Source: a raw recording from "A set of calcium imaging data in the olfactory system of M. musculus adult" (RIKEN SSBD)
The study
In vivo two-photon GCaMP imaging (Olympus FV1000) of the adult mouse olfactory system, from sensory neurons to mitral/tufted (M/T) cells, comparing activity during nasal airflow (natural breathing, artificial sniffing or continuous flow) and during odors at several dilutions.

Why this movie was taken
It is one trial of a series using octylamine 1:100 (from label 'Oca100') under continuous or periodic airflow; this one is continuous (from label 'Con'), though the odor itself may be pulsed. The target is the olfactory bulb, inferred to be M/T dendrites in glomeruli. GCaMP (variant not recorded) brightens when calcium rises. Both panels show the same 509 x 24 µm strip, 0.66 µm per pixel, enlarged 3x. Top: gray fluorescence, fixed contrast, lightly smoothed. Bottom: dF/F against the 47-52 s mean (4 µm blur, detector offset not subtracted); black no change, red +30%, yellow +80%, white +150% or more, blue -25%, cyan -50%. 207 frames, 0.106 s apart, each the mean of 3 scans, cover 47.0-68.8 s of a 76 s recording. Odor timing was not recorded; onset near 54 s is inferred from sampled trials of the series. No breathing trace; no motion or bleaching correction, so movement or drift can mimic signal. The trial was not selected for its content and may be uneventful.

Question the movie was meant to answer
Does fluorescence along the strip change around the inferred odor time under continuous airflow, and if so where, when and in which direction?

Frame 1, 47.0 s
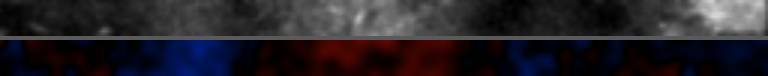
The mouse olfactory bulb is probably resting between odors here, with mitral and tufted (M/T) cells showing modest, patchy calcium fluctuations. In the bulb, axons of sensory neurons expressing the same odorant receptor converge on glomeruli, where they release glutamate onto M/T apical dendrites. Periglomerular and granule interneurons inhibit those cells, so an odor can raise calcium in some glomeruli and lower it in others. Airflow matters because sensory neurons also respond to mechanical pressure; continuous flow should remove much of the sniff-locked rhythm and leave a steadier drive. The trial asks how M/T dendrites respond to octylamine, an amine, against that background.

The strip crosses several patches of brighter GCaMP neuropil, probably separate glomeruli: a strong one at one end, a broad central one with fine bright processes, and a dimmer one beside it, with dark tissue between. Resting brightness mixes GCaMP expression, focus and calcium, so it does not rank their activity. Relative to the 47–52 s mean, the central patch is slightly raised and its dimmer neighbour slightly lowered, while the brightest patch stays near baseline. These opposite deviations suggest independent spontaneous activity in different glomeruli, although one frame cannot exclude noise or small tissue movement. The inferred odor time is still about 7 s away.

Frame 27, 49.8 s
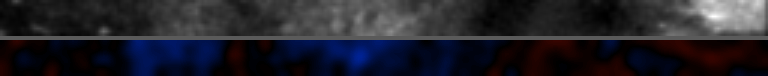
The glomeruli are still in their pre-odor state, but at least one seems to fire in brief bursts of its own. Across the dimmer patch, GCaMP rose together to about 15–20% above its mean near 47.4 s, was back near baseline by 47.7 s and rose again, more weakly, near 48.2 s. The central patch also rose, to about 15% along its upper processes, but a frame later at 47.5 s, and again to about 10% near 48.8 s, most clearly along one bright process; it has now fallen slightly below its mean. The brightest patch stayed within about 7%. Rises that fill one patch, differ in time and size between patches and occur with no measurable sideways shift of the tissue fit M/T tufts sharing input within a glomerulus better than movement, although depth changes are harder to exclude.

Because the baseline average includes these bursts, the dips in both patches, including the one noted at 47.0 s, may be quiet gaps rather than inhibition. Leftover breathing-linked drive or spontaneous sensory input could trigger the bursts. Any odor response must stand out from them.

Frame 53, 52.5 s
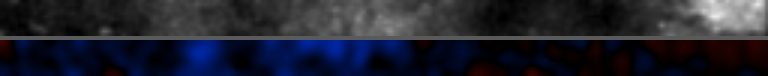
The dimmer glomerulus keeps producing brief calcium transients before the inferred odor onset. GCaMP rose across most of this patch to about 15–20% above its mean near 50.8 s, faded by 51.1–51.3 s, rose again to a similar level near 52.0 s and is now slightly below the mean. With the bursts at 47.4 and 48.2 s, this supports recurrent input shared by its M/T tufts. The intervals range from under 1 s to more than 2 s, which fits irregular spontaneous input better than a steady breathing rhythm. In trials with periodic airflow over the same tissue, this glomerulus does not follow the artificial sniff while the other two do, so airflow is probably not its main drive.

The central patch changed only weakly and is now also below its mean. The brightest patch wandered within about 10% of its mean, with no consistent relation to the dimmer one, so these frames give no sign of inhibition between them. The tissue does not shift sideways, and a transient confined to one patch is more easily explained by calcium than by movement.

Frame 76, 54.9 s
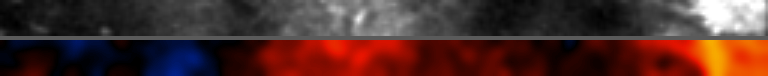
Octylamine has probably reached the nose, and the glomeruli are answering selectively. Between 54.5 and 54.9 s, GCaMP rose about 50–60% above its mean in the brightest patch and about 20–30% across the central one, both at or slightly below baseline just before. The brightest patch had barely fluctuated until now, so this exceeds its spontaneous range, and its rise begins about 0.1 s before the central one's. The same two patches rise at nearly the same moment in another continuous-airflow octylamine trial, which favors a stimulus over chance movement. Glutamate from odor-activated sensory axons would depolarize the tufts and open NMDA receptors and voltage-gated calcium channels.

The dimmer glomerulus does not join in. It burst to about 20% above its mean at 53.6 s, as strongly as before, fell to about 15% below by 54.5 s and is about 5% below now. Because that dip preceded the visible rise, it may be another quiet gap rather than odor-driven inhibition. The weak rise between the two active patches could be out-of-focus glow or dendrites. Persistence over the next seconds would separate an odor response from a brief burst.

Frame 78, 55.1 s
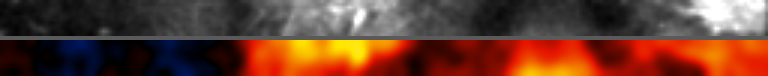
The odor response is spreading to more glomeruli, and they are switching on in sequence. GCaMP in the central glomerulus climbed from about 25% to 70–80% above its mean, strongest along its bright processes. Over the same 0.2 s, the dark tissue between the two active patches went from near baseline to about 60% above it at one edge of the strip. Only weakly changed tissue separates this area from its neighbors, so it is probably a third, dimly labeled glomerulus or its edge, which makes the out-of-focus glow from those neighbors I suggested at 54.9 s less likely.

The brightest glomerulus reached half its rise first, the central one about 0.08 s later and the possible third one about 0.15 s later. The same order appears in other octylamine trials of this field. Such differences could reflect receptor sensitivity or local inhibition; glomeruli driven by one odorant can already differ in latency in the glutamate they receive (PMC8059884). The brightest one peaked near 55.0 s and has eased to about 40–50%. Between artificial sniffs in periodic-airflow trials it falls at least as fast, so calcium can explain this speed. The dimmer glomerulus stays slightly below its mean, giving no support for odor-driven inhibition.

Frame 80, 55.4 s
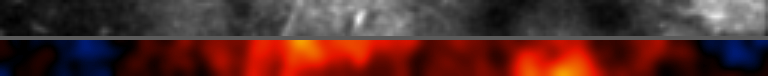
The glomeruli now differ in how long they respond. The possible third, dimly labeled one eases from about 60% to 40–50% above its mean at its strongest edge, and the central glomerulus from 70–80% to about 40%, perhaps through sensory adaptation or feedback inhibition of its M/T tufts. Their responses have outlasted the brightest glomerulus's.

The brightest glomerulus falls from about 40–50% above its mean to around baseline within 0.3 s, with one part up to about 10% below. Signals in this glomerulus drop as quickly between artificial sniffs in periodic-airflow trials, so the speed is within reach of the indicator. A pause in odor drive, if octylamine arrives in pulses, or quick inhibition could produce it; a depth shift is possible but not needed.

Far beyond the dimmer glomerulus, dark tissue has begun to lose signal, a few percent below its mean. This is small but follows the odor rise. Reduced activity could cause it, as could more blood absorbing the light.

The dimmer glomerulus edges to about 10% above its mean, within its spontaneous range. Its earlier dip therefore looks more like a quiet gap than sustained odor-driven inhibition.

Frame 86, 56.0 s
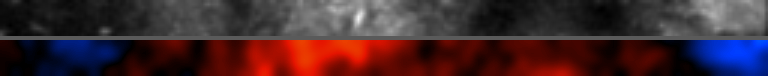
A second round of excitation reaches the brightest and central glomeruli but not the possible third one, as expected if octylamine drive is pulsed. The brightest glomerulus rebounded to 20–30% above its mean near 55.6 s, about 0.55 s after its first peak. The central one followed within about 0.1 s, reaching about 60% along its upper processes at 55.7–55.9 s before easing to 30–40%. The flank beside the central glomerulus fell slightly below baseline during this peak. A similar dip opposite to the brightest glomerulus accompanies the response in another continuous-airflow trial, so it is probably part of the response rather than a chance focus shift.

The possible third glomerulus faded to about 10% by 55.7 s and barely answered the second round. It therefore behaves as an onset responder; adapting input over successive odor inhalations is known from other bulbs (PMC8059884), and local inhibition could add to it.

The brightest glomerulus has now sunk to about 15–25% below its mean, about 0.6 s after its previous trough. Withdrawal of ongoing drive between pulses, or inhibition, could take it below rest. The dark tissue beyond the dimmer glomerulus stays about 6% below its mean.

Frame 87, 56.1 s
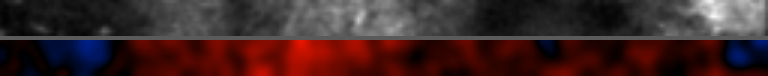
The brightest glomerulus is already recovering from its second dip, so its M/T tufts are following a fast cycle rather than being steadily inhibited. Within one frame, its GCaMP signal rose from about 15–25% below its mean to near baseline. Its troughs, near 55.4 and 56.0 s, are about 0.6 s apart. That is the period of the artificial sniff in this experiment's periodic-airflow trials, so pulsed octylamine or a leftover flow cycle is a more specific explanation than free breathing. Renewed calcium entry with each pulse could brighten the tufts this fast, as it does in those periodic trials. The spot beside the central glomerulus's main process fades in the same frame, but so does the surrounding glomerulus, which falling calcium explains without a focus change.

The central glomerulus remains raised across most of its width, easing from about 35% to 20% above its mean along its upper processes. Its elevation has now lasted through both dips in its neighbor, which supports continuing odor drive. The dimmer glomerulus is only about 10% up, within its spontaneous range.

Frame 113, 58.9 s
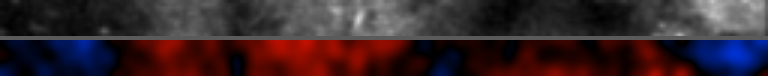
The brightest glomerulus is now locked to a regular cycle of about 0.6 s, probably pulses of octylamine arriving in the continuous airflow. GCaMP peaked near 56.2, 56.8, 57.4, 58.0 and 58.6 s, between a few percent and 20% above its mean, and fell to 15–20% below it between peaks. No such rhythm was present before the odor. It keeps nearly the same timing relative to odor onset in another continuous-airflow trial, and its period equals the artificial sniff of the periodic trials. Free breathing would not be expected to hold that timing. Tissue shift stays below about 0.3 µm and stable landmarks elsewhere do not cycle, so movement is a weak explanation. The troughs below rest suggest that ongoing airflow drive is withdrawn or inhibited between pulses.

The central glomerulus still holds an odor-period response but less strongly. It averages about 25% above its mean along its upper processes, with a peak near 40% at 57.5 s and lows near 10% at 58.4 s. It follows the cycle weakly and slightly later. The flank beside it cycles opposite to the brightest glomerulus.

The dimmer glomerulus fluctuates without this rhythm, and the dark tissue beyond it remains about 6% below its mean.

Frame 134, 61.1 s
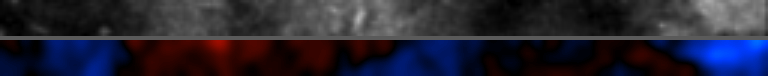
Octylamine delivery has probably ended: the 0.6 s cycle in the brightest glomerulus stops. Its M/T tufts peaked near 59.2, 59.8 and 60.4 s, each about 12–14% above the mean, and then missed the next beat. Ten peaks in all, from 55.0 to 60.4 s, therefore mark about 5.5 s of pulsed drive. GCaMP instead sank to about 25% below its mean by 60.8 s and has only begun to recover. The same stop and undershoot occur in the other octylamine trials of this field. The undershoot could be withdrawn drive after adaptation or lingering inhibition; in other work, falls in M/T calcium usually accompany less glutamate input rather than inhibition alone (PMC8059884).

The central glomerulus still reached about 30% along its upper processes at 59.3 and 60.0 s, then fell steadily from 60.4 s to about 10%, in step with the end of the cycle and slowly enough for calcium clearance. The flank dipped below baseline while the brightest glomerulus was high, as in earlier cycles.

The dimmer glomerulus only fluctuated within its usual range. The dark tissue beyond it is at its lowest, about 8–9% below its mean.

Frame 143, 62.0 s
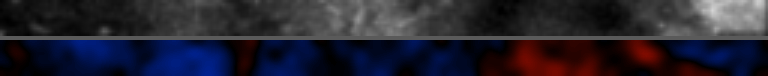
The central glomerulus has returned to its resting range, so its odor-driven M/T activity has probably ended. Its GCaMP signal fell to near baseline by 61.2–61.4 s, rose briefly to about 10% along its upper processes at 61.7 s, and is now slightly below its mean. The dimmer glomerulus had a similar small transient, rising to about 10% at 61.6 s and falling to about 10% below its mean now. Both are within their spontaneous ranges.

The brightest glomerulus recovers gradually, from about 25% below its mean to near it, without the 0.6 s cycle it showed during the odor. This slow return over more than a second fits M/T tufts regaining their resting airflow drive, or inhibition wearing off. Its smooth course and its repeat in other trials make refocusing less likely.

The dark tissue containing the possible third glomerulus stays about 7–12% up from 61.4 s. In periodic-airflow trials it rises 10–20% during the same period, so a weak off response is possible, though its low resting signal makes this weak evidence. The tissue beyond the dimmer glomerulus remains about 6–8% below its mean.

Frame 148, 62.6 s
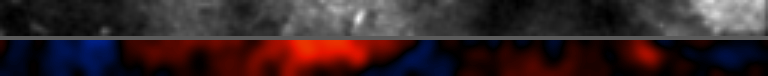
The central glomerulus brightens again about 2 s after the odor-locked cycle stopped, so its M/T tufts are active without detectable odor pulses. Its GCaMP signal stepped from about baseline to 20% above its mean along its upper processes between 62.1 and 62.2 s, then climbed to about 30% by 62.5 s. The main process became more distinct with the step and one flank dimmed, but the tissue shifted by no more than about 0.2 µm. In the other octylamine trials of this field the central glomerulus also rises again within a few seconds of the odor's end, which favors a post-odor response over a focus change confined to this trial. Lingering odorant, rebound after inhibition or restored airflow drive could cause it.

The dimmer glomerulus joined only near 62.4 s, rising from below its mean to about 8% above. This is within its spontaneous range, so a link to the central rise is not established. The brightest glomerulus merely drifted toward baseline, so any drive was not uniform.

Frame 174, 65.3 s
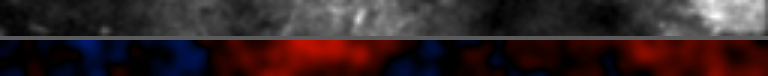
The central glomerulus is building a slow post-odor response, with irregular bursts on top. Averaged over a second, GCaMP along its upper processes grew from about 15% above its mean near 62.5 s to about 25% by 64.5 s. Within that rise it dropped to below 10% at 63.9–64.0 s, reached 35–40% at 64.7–65.0 s and is now about 20%. A similar climb follows the odor in the other octylamine trials and is absent before it, so the M/T tufts probably remain more excitable or still receive odor or airflow drive.

The dimmer glomerulus was about 10–15% up at 63.4–63.5 s and burst to about 22% at 65.0 s, as strong as any earlier burst. It shared that moment with the central glomerulus but not the central rise at 64.7 s, so some input may be common while much is not. The main process fades and sharpens with its glomerulus, as changing calcium would make it do; focus could contribute.

The brightest glomerulus is now about 8% above its mean, so its post-odor decrease was temporary. The dark tissue beyond the dimmer glomerulus has also nearly recovered, to within about 2% of its mean.

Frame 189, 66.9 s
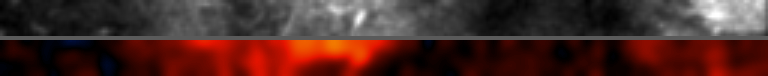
The central glomerulus stays strongly raised about 5 s after the odor-locked cycle stopped, with its M/T tufts still active in bursts. Its GCaMP signal rose from about 20% to about 40% above its mean along the upper processes at 65.4–66.1 s, fell to about 5% by 66.4 s, and is back above 40%. Peaks near 65.0, 65.9 and 66.9 s are about 1 s apart, but three peaks do not establish a rhythm, and an extra rise at 65.5 s breaks the pattern. The fall of about 30% in 0.3 s is within the speed this glomerulus shows between artificial sniffs in periodic-airflow trials, so calcium alone could explain it. The main process fades with it and returns, as expected when its own calcium changes.

The dimmer glomerulus was about 10% below its mean at 65.6 s as the central one rose, about 8% above it at 66.4 s as the central one fell, and joins only now, at about 13%. My 65.3 s suggestion of some common input therefore receives little support; separate inputs or local inhibition could set their timing. The brightest glomerulus stays about 10–15% up, so the drive does not affect the strip uniformly.

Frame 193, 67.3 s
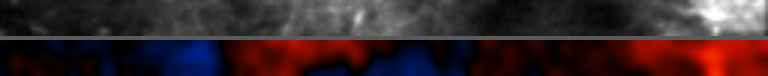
The M/T tufts in the central and dimmer glomeruli appear to be between bursts of input, with calcium entry falling in both. GCaMP along the central glomerulus's upper processes held near 45% above its mean until 67.0 s, then fell steadily to about 15% by now. This peak came about 1 s after the previous one, but such irregular bursts do not yet identify a breathing rhythm. The main process dims but keeps much of its shape, so reduced calcium explains this fall well.

The dimmer glomerulus starts falling at about the same time and drops from about 13% above its mean to 5–10% below. One central flank also dips slightly below baseline, while the brightest glomerulus climbs from about 12% to just over 20%. Inhibition between glomeruli could produce this opposition, but over the seconds since the odor the brightest and central ones show almost no consistent relation, so independent drive is at least as likely. The brightest one's rise means it is not simply steady, as my last note implied.

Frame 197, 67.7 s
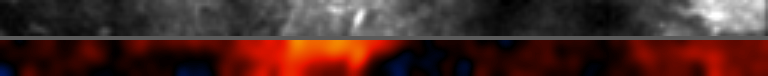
The M/T tufts of the central glomerulus receive another burst of input. GCaMP along its upper processes crept from about 15% to 20% above its mean by 67.5 s, then climbed to about 30% and now 45–50%. Only about 0.75 s separates this from the previous peak, so the bursts are not keeping a strict 1 s rhythm. Rapid calcium entry through NMDA receptors and voltage-gated channels could explain the acceleration. The adjoining flank recovers from below baseline to near it, which also favors calcium. The main process and the spot beside it brighten with the rest of the glomerulus, as shared input to its tufts would produce, although a small depth change cannot be excluded.

The dimmer glomerulus rises in the same step, from about 8% below its mean to just above baseline by 67.6 s, but goes little further. Recovery from a quiet gap or inhibition fits. The brightest glomerulus eases from just over 20% to about 15%; this is slight and slow, and inhibition between glomeruli remains only one possibility.

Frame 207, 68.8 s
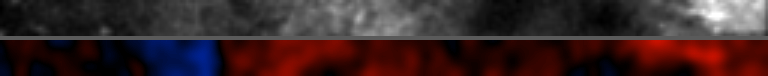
The central glomerulus's burst has ended, and its M/T tufts are settling as the trial closes, still above rest. GCaMP along its upper processes fell from 45–50% above its mean to about 25% by 67.9 s, hovered at 15–30%, and is now about 12%. The first drop is within the speed this glomerulus shows in periodic-airflow trials, and the main process stays sharp, so falling calcium explains it. With only a weak bump near 68.5 s, the late bursts show no steady rhythm.

The dimmer glomerulus dips to about 3–8% below its mean at 68.0, 68.5 and 68.8 s, returning to or slightly above baseline between, too quickly to indicate lasting inhibition. The brightest one reaches about 23%, then eases to about 15%.

Overall, the rises from 54.8 s and the ten-beat, 0.6 s cycle that followed in the brightest glomerulus are the best candidate octylamine response. They begin together, stop near 60.4 s and recur in a second continuous-airflow trial. The late central activity is a slower post-odor change whose bursts could reflect breathing, airflow or lingering odor drive.

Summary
In each olfactory bulb glomerulus, axons of sensory neurons sharing a receptor excite mitral/tufted (M/T) dendrites, while interneurons restrain them. Before the inferred odor onset, the dimmer glomerulus burst briefly (47.4, 50.8, 52.0, 53.6 s) while the central and brightest ones changed less. From 54.8 s, GCaMP rose in sequence: the brightest glomerulus first, the central one about 0.08 s later, and dark tissue between them, possibly a third, dimly labeled glomerulus, about 0.15 s later. By 55.1 s they reached about 60%, 70–80% and 60% above their means. The dimmer glomerulus did not join.

The possible third one answered only at onset. The brightest one then cycled every 0.6 s, peaking ten times from 55.0 to 60.4 s and dipping to 15–20% below its mean between most of the later peaks. When the cycle stopped it sank to about 25% below and recovered over about 2 s. The central response stayed about 25% up, fell to baseline by 61.4 s, then rose again from 62.2 s to irregular peaks of 40–50%. The odor was probably pulsed; adaptation, inhibition and airflow drive could shape the rest.

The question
Yes. Fluorescence changes near the inferred odor time: between 54.8 and 55.1 s it rises in the brightest, central and possible third glomeruli, but not in the dimmer one. The 54.9 and 55.1 s frames show this best. The main direction is upward and selective, followed by a 0.6 s cycle until about 60.4 s, clearest in the brightest glomerulus. Decreases also occur: the brightest glomerulus between beats (56.0, 58.9 s) and after them (61.1 s), and dark tissue beyond the dimmer glomerulus, about 6–8% down from 55.5 to 63 s. These changes recur at the same places, nearly the same times, in a second continuous-airflow trial. Sideways shift stays below about 0.3 µm and stable landmarks do not cycle, so movement is an unlikely main cause. Octylamine itself is not proven: odor timing was not recorded, no odor-free trial was compared, and depth shifts are not fully excluded.

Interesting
1. The dimmer glomerulus bursts throughout yet shows neither the 55.1 s response nor the 0.6 s cycle. Periodic airflow does not pace it either, so it probably receives spontaneous input and is not tuned to octylamine. Moderately sure of the difference, unsure of the cause. Test with a breathing trace, blank trials, other odors and nostril block.

2. One odor gives three time courses: a cycle with undershoot in the brightest glomerulus, a sustained rise in the central one and an onset-only response in the possible third. Adapting sensory input could produce this without inhibition, since M/T suppression elsewhere usually accompanies less glutamate (PMC8059884). Confident in the patterns, low confidence in the mechanism. Test with glutamate imaging, a recorded odor valve signal and local GABA receptor block.

3. The central glomerulus falls silent as the odor cycle ends, then rises again for at least 6 s, as it does in the other octylamine trials. Rebound, lingering odorant or a lasting change in responsiveness to airflow could cause it. Fairly sure it follows the odor, low confidence in why. Its bursts have no steady rhythm. Test with longer recordings, clean-air trials and odor of different durations.

